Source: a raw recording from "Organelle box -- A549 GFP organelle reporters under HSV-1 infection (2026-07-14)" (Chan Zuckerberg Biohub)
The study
Live human A549 lung adenocarcinoma cells, each well carrying one GFP-tagged organelle marker, are left uninfected or given mCherry-tagged herpes simplex virus 1 (HSV-1) at MOI 3 and filmed on a spinning-disk confocal.

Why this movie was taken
It is one of 32 infected fields for this marker (wells C2, D2), beside 18 uninfected fields (A2, B2), in a collection on organelles during infection. It was not chosen for what it shows. Top left: GFP marker, labelled EDC4 (P-bodies); the name is doubtful, as the pattern matches ATG101 (autophagosome formation sites) on other plates and lines may have been swapped. Top right: label-free phase, one plane. Bottom left: viral mCherry, which fills infected cells, one plane. Bottom right: Hoechst (DNA), one plane. Seven frames, at 0, 3, 6, 9, 12, 15 and 18 h after virus addition; 0.351 µm per pixel. GFP is a maximum projection that may not span the cells' depth. Fluorescence is reduced in size, at fixed contrast with gamma 0.7; bright parts can saturate. Bleaching, drift and focus are uncorrected. Cells can move, divide or detach unseen between frames.

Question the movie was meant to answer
Do the GFP marker's pattern, cell shape, nuclei and viral mCherry signal change over 18 h after HSV-1 is added, and if so when and in which cells?

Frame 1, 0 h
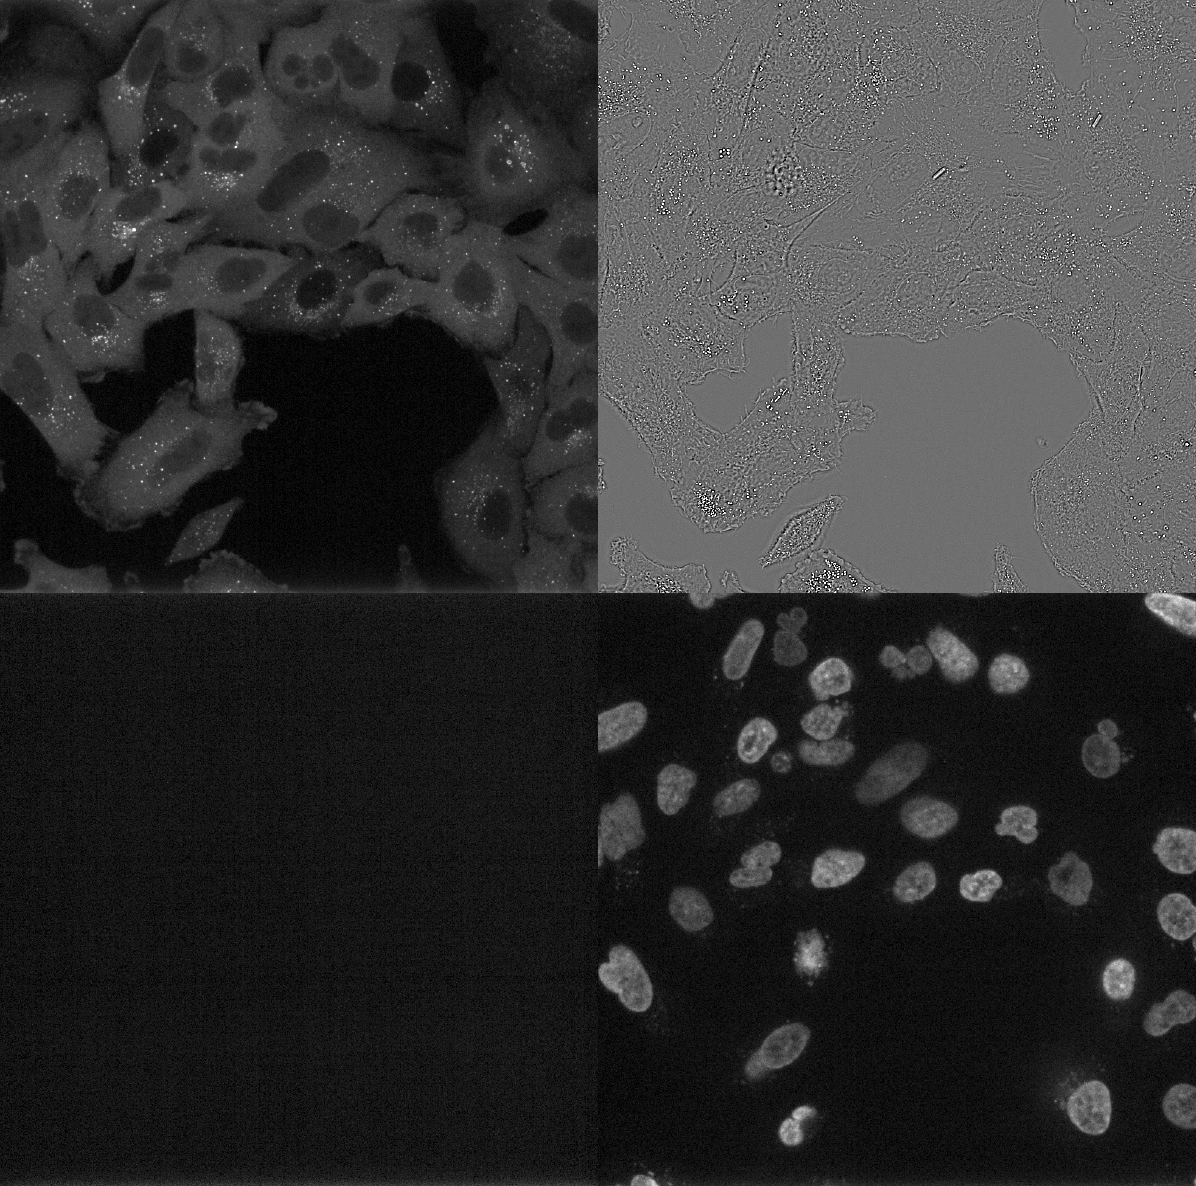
These A549 lung adenocarcinoma cells form a patchy, spread epithelial sheet with open, cell-free ground, and they have just met HSV-1. The GFP marker is spread through the cytoplasm, largely kept out of nuclei, and concentrated in small puncta, scattered in some cells and clustered beside the nucleus in others. If it is EDC4, the puncta are P-bodies, condensates where untranslated mRNAs gather with decapping factors; if it is ATG101, they are sites where the ULK1 complex starts autophagosomes. This frame cannot settle which.

Either identity puts the marker in HSV-1's path. In other work, the virus delivers its genome through nuclear pores, replicates in nuclear compartments that displace host chromatin, degrades mRNA with its vhs nuclease, and restrains autophagy through ICP34.5. At MOI 3, about 95% of cells should receive at least one infectious particle, if the titre holds for A549.

For now the cells look uninfected: none has detectable mCherry, so viral expression has not begun, though bound or entering virions would be invisible. Most are flat and attached, with textured chromatin. Several already have lobed or fragmented nuclei, probably from faulty divisions, and one above the gap is vacuolated; these abnormalities predate any viral effect.

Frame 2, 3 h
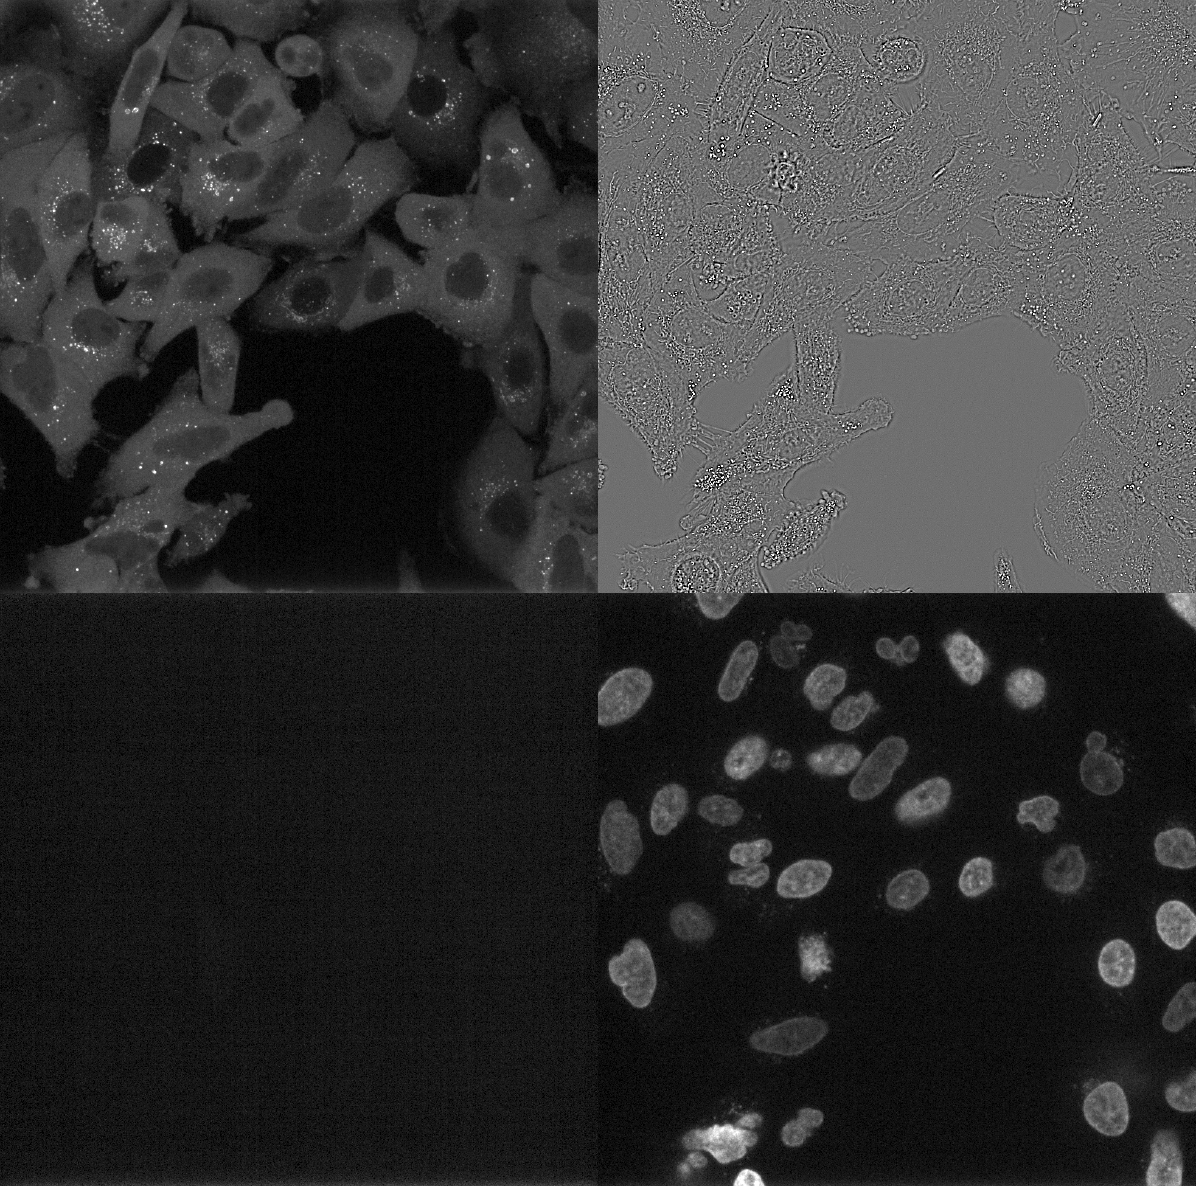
Viral expression has just become detectable in one cell while the rest of the infection stays silent in the reporter. The small spindle cell at the gap's edge carries a faint mCherry haze in its own outline, barely above background; no other cell is convincingly positive at 3 h. In other work with an HSV-1 mCherry reporter, most cells switched on between about 1.7 and 5 h at MOI 5 (PMC5671993), so the silence of the others doesn't show they are uninfected.

The cells are also shifting. Many have narrower bodies with clearer gaps between neighbours, and the multilobed-nucleus cell at the top has rounded up, but the cells still cover about the same ground as at 0 h, so this is rearrangement rather than net retraction. Uninfected fields spread slightly over the same interval. Early viral effects on adhesion could loosen the sheet, but so could ordinary motility, since A549 cells crawl; below the gap, cells have moved together and one extends a blunt protrusion into open ground.

The marker's puncta persist, often beside nuclei, without a consistent gain or loss. Its diffuse signal looks brighter in several cells, probably because they are thicker. Some nuclei look smoother with a more distinct rim, but with one focal plane this isn't yet convincing chromatin displacement. The early-expressing cell keeps its ragged, granular DNA, which argues against a normal passing mitosis.

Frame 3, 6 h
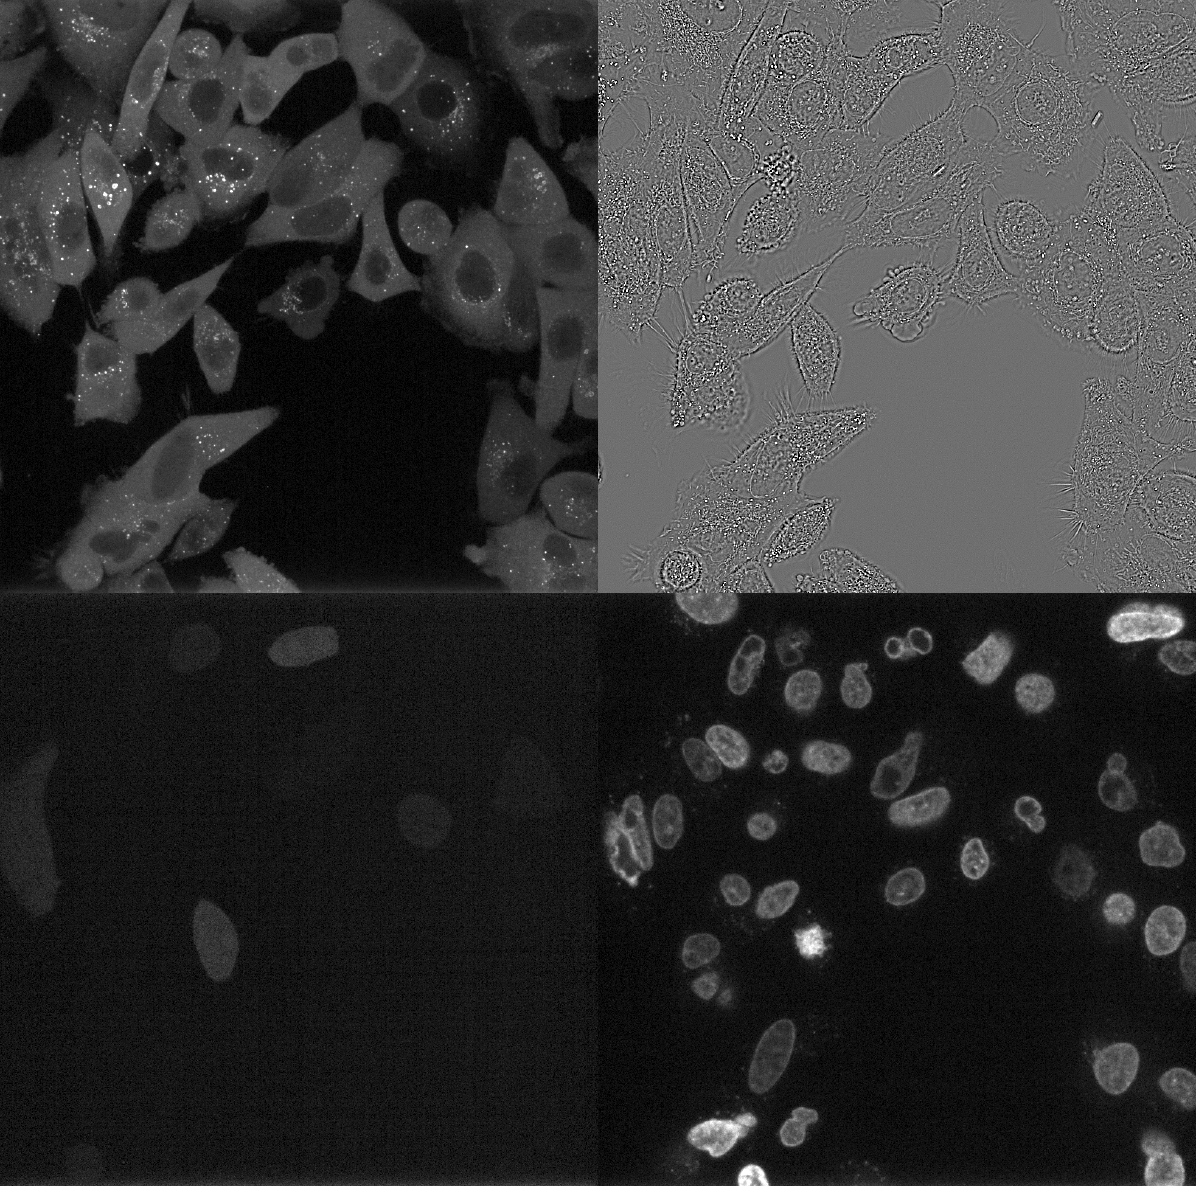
The virus is now expressing its genes visibly in several cells: by 6 h mCherry is clear in about five, faint in perhaps two or three more. Most of these have remodelled nuclei. The brightest, at the top, has two lobes with DNA pushed into thin rims around hollow centres; similar rims appear in a rounded cell right of the sheet's centre and in the left-edge cell. Such hollow nuclei are absent from uninfected fields, so this fits replication compartments displacing chromatin, although a single plane can exaggerate it. Several early positives already had lobed nuclei, so their shape alone isn't viral. The gap-edge cell, the first to express, is now plainly positive, its ragged DNA compact while its body stays spindle-shaped, still unlike ordinary mitosis.

The sheet is breaking up as cells narrow and separate, so cells cover about 54% of the field instead of 65%, while uninfected fields keep filling in. The retraction therefore goes with virus addition, yet it includes mCherry-negative cells, which may be infected but not yet reporting, or responding to their neighbours.

Marker puncta look larger and brighter in some negative cells and sparse in two positive rounded or compact cells, but persist in the left-edge one: no consistent infection-linked change yet.

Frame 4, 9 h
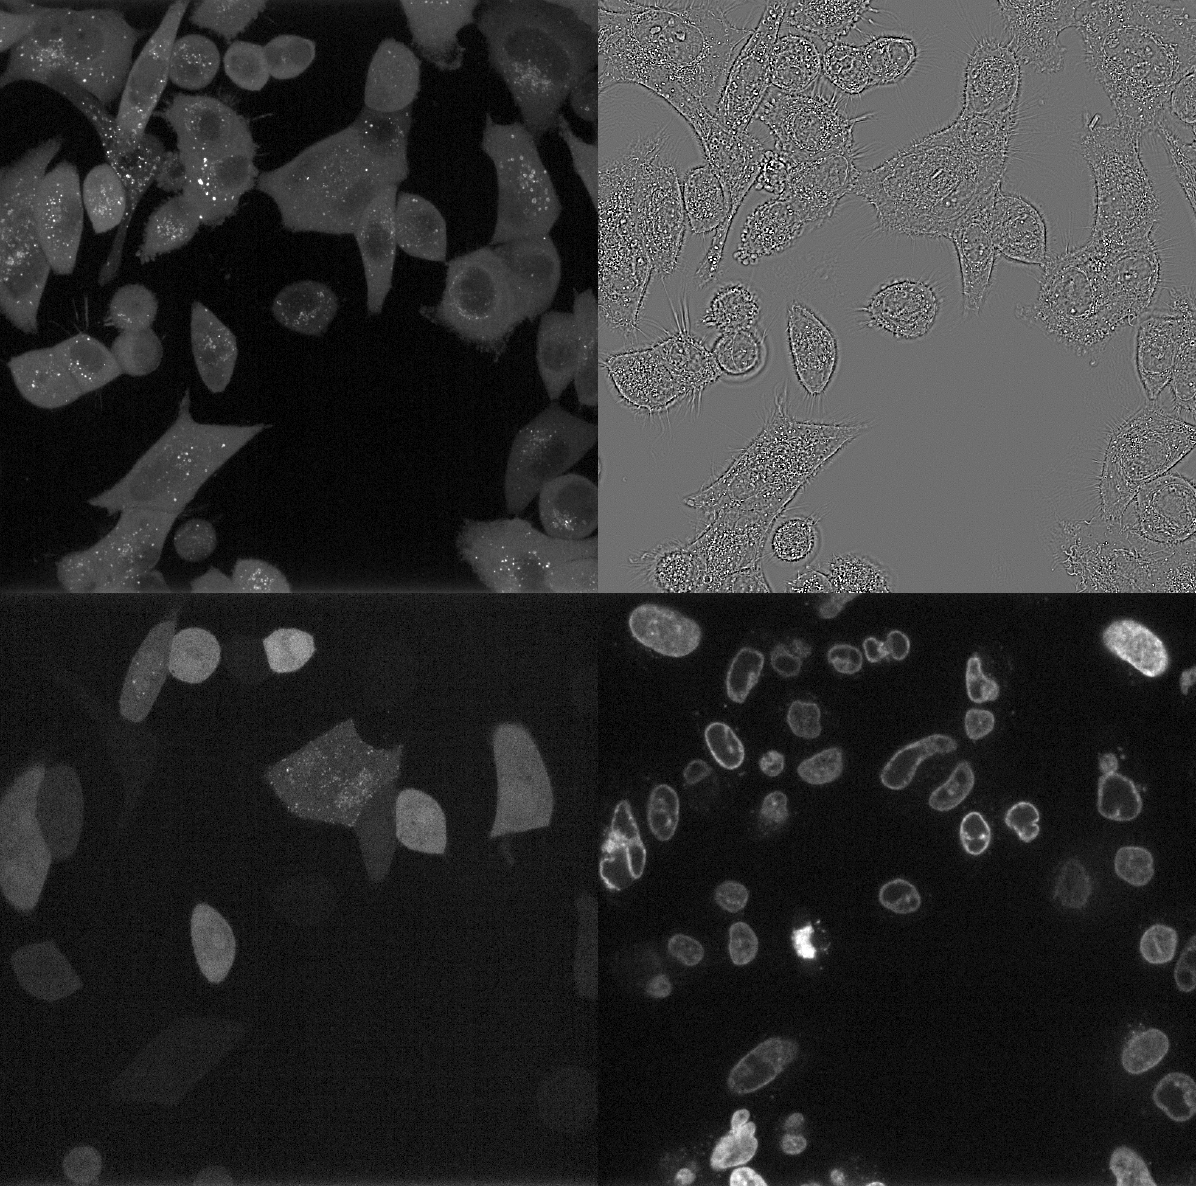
Infection is now spreading through the expression programme of many cells, and two central cells have probably fused. Every clear 6 h positive is brighter in mCherry, and clear positives have risen from about five to at least a dozen, with several more faintly positive, so cells are reaching viral expression at different times.

Nuclear remodelling spreads with it: chromatin in the right-hand cell, the notched nucleus beside the central cells and the isolated cell in the gap has moved to thin rims and strands around dark interiors, probably displaced by growing replication compartments. The upper-left spindle cell already had such voids at 6 h, when its mCherry was only at the limit of detection, so remodelling can precede a clear reporter signal. Some negative nuclei remain evenly textured.

At 6 h the two central cells met at a visible border, differed in diffuse marker, and only the upper showed faint mCherry. Now both signals run evenly through one outline holding both nuclei, as expected if viral glycoproteins joined their membranes and the cytoplasm mixed; overlap is a weaker alternative. mCherry puncta lie scattered over cytoplasm and nuclei, their identity unclear. The gap-edge cell's DNA has collapsed to one side with fragments, suggesting nuclear damage. Marker puncta remain sparse in rounded positives but persist in several spread ones, so infection hasn't uniformly cleared them.

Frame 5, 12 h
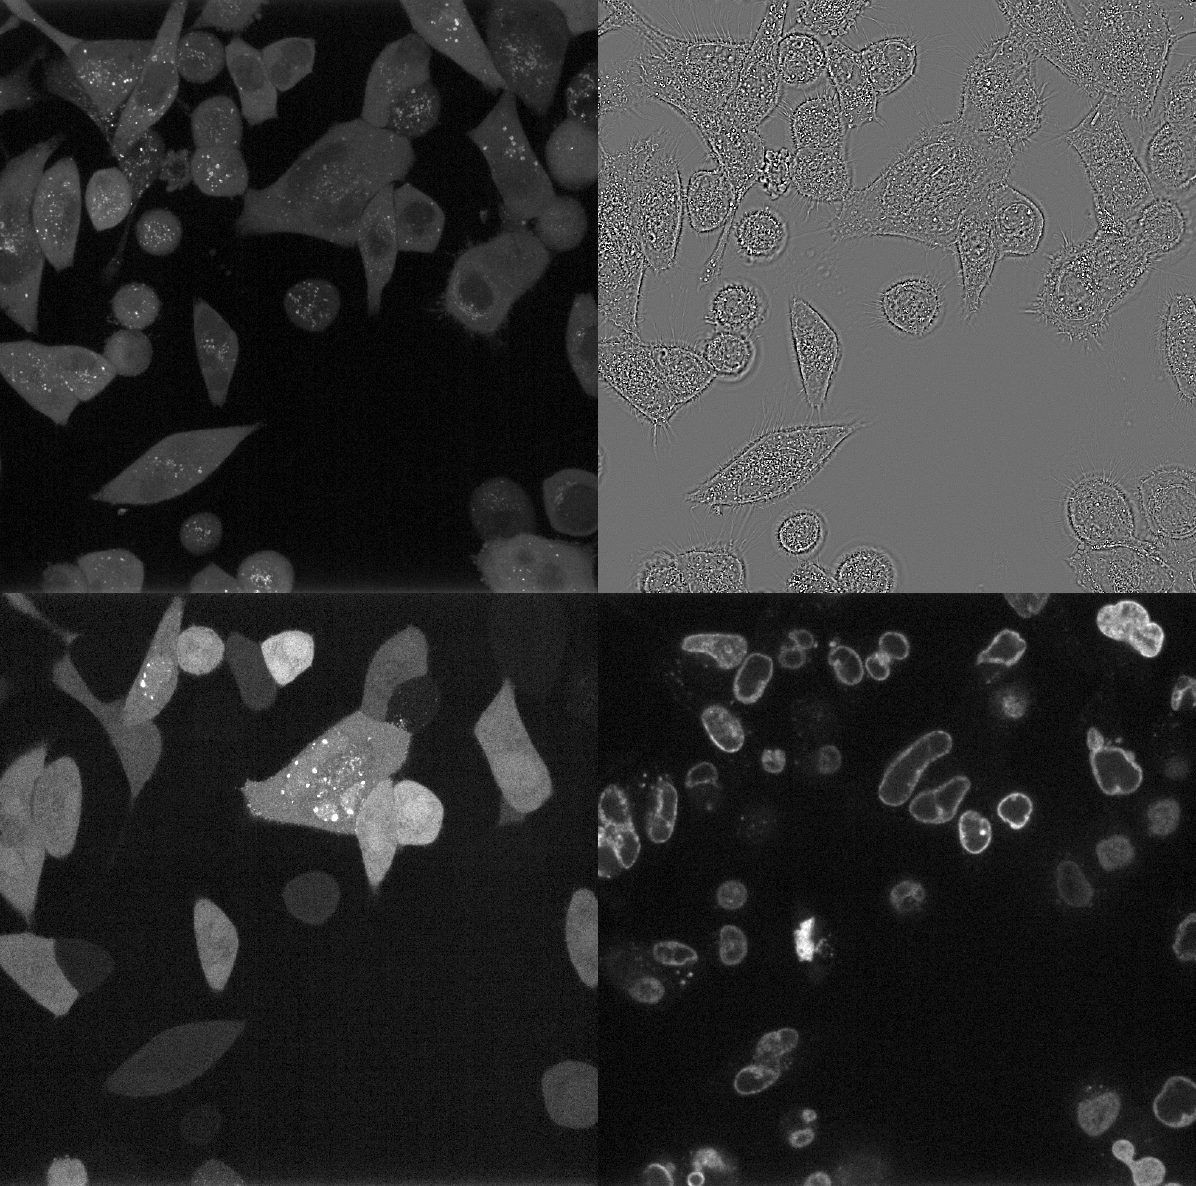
The virus is now in a high-expression phase in many cells: nearly every earlier positive is brighter in mCherry, and weak or undetectable cells, including the spindle cells beside the central cell and at the upper left, have become clearly positive. The large central cell has changed most. Its scattered small mCherry puncta have given way to larger, brighter bodies, nearly all lying just inside or on the outlines of its two nuclei, which fits viral assemblies or protein aggregates at the nuclear edge; a cluster of smaller puncta sits between the nuclei. The two nuclei have swollen, with dark interiors and thin chromatin rims, and still share one outline, which supports fusion. The dimmer arched upper neighbour remains sharply bounded.

In this cell the brightest marker puncta have faded to fine, dim spots as mCherry rose, suggesting dispersal, but bleaching or focus could contribute. Puncta persist in other positives. Several mCherry-negative or faint cells have rounded while keeping clustered puncta, so rounding alone doesn't remove them. The lower spread cell has narrowed into a spindle with only faint mCherry, so retraction doesn't simply track reporter level; its single long nucleus has become two lobes with thinning interiors, so nuclear remodelling has begun there too.

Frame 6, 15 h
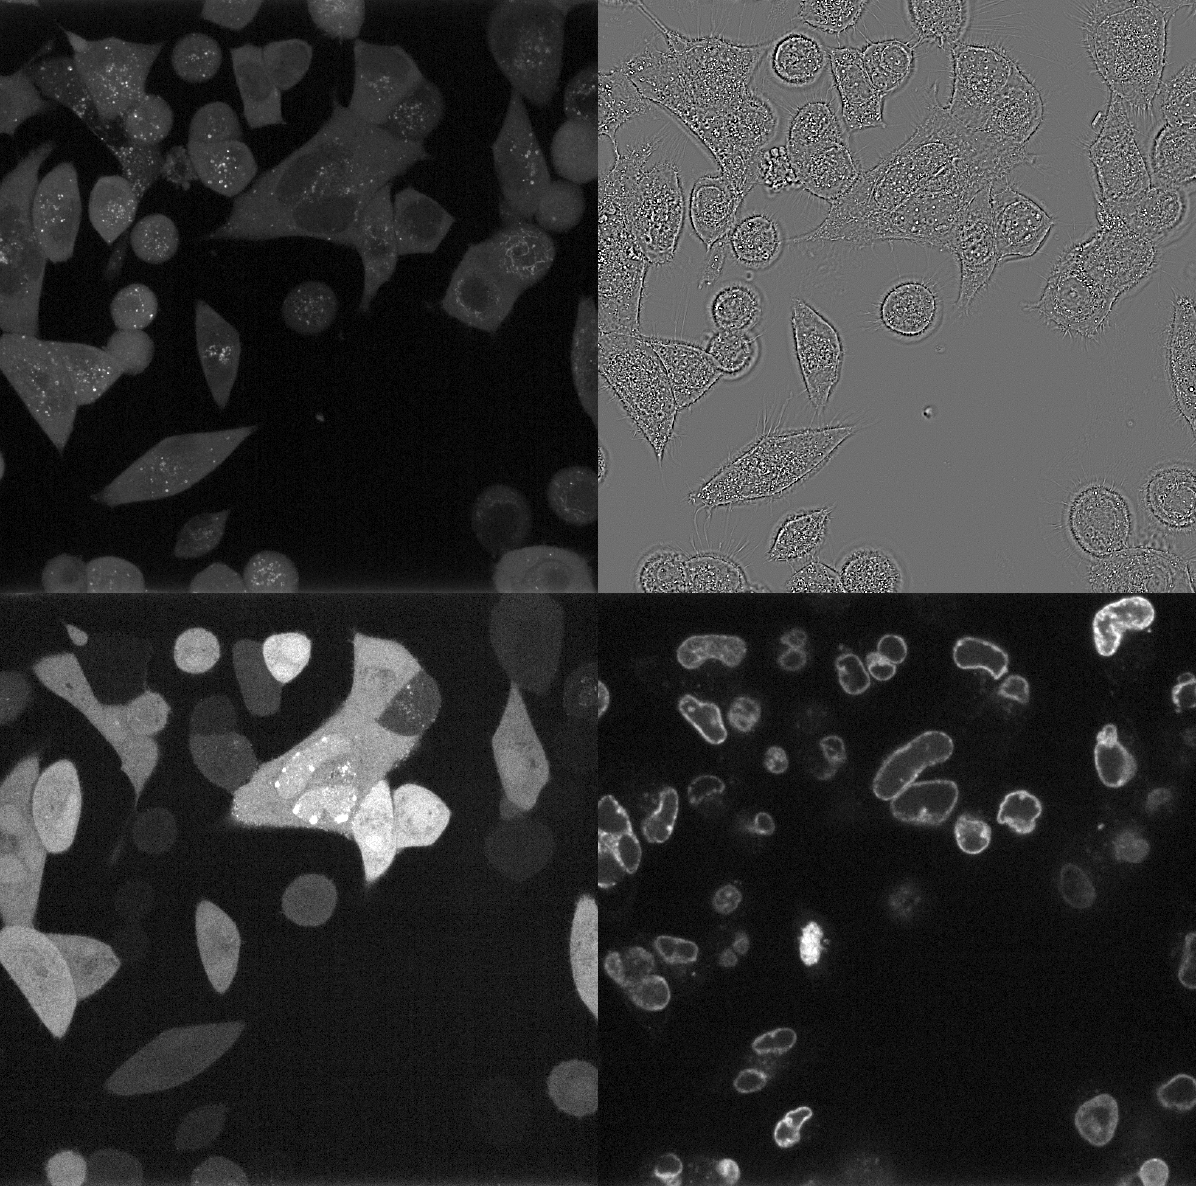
The infected cells are still building up viral protein, each on its own schedule. The arched upper neighbour shows this: its mCherry has more than doubled and now matches the large central cell, so their shared border vanishes in that signal. The marker still separates them, being slightly brighter in the neighbour with a step at the interface, so its cytoplasm has probably not mixed; the two have simply reached similar reporter levels. The neighbour with dimmer mCherry also keeps a sharp edge and carries fine mCherry puncta.

In the central cell the two nuclei continue to swell and hold more mCherry than the surrounding cytoplasm, with the brightest bodies along or inside their outlines, consistent with nuclear viral assemblies or protein aggregates. Its marker puncta, dim at 12 h, stand out again between the nuclei, so their fading wasn't a lasting loss.

More rounded cells have become faintly positive. The small lower cell has respread into a spindle, so rounding can reverse. Marker structures persist in many cells: puncta cluster over the gap-edge cell's compact DNA, while in a faintly positive right-hand cell the marker forms threads around the nucleus rather than separate dots, a change in organisation whose cause is unclear.

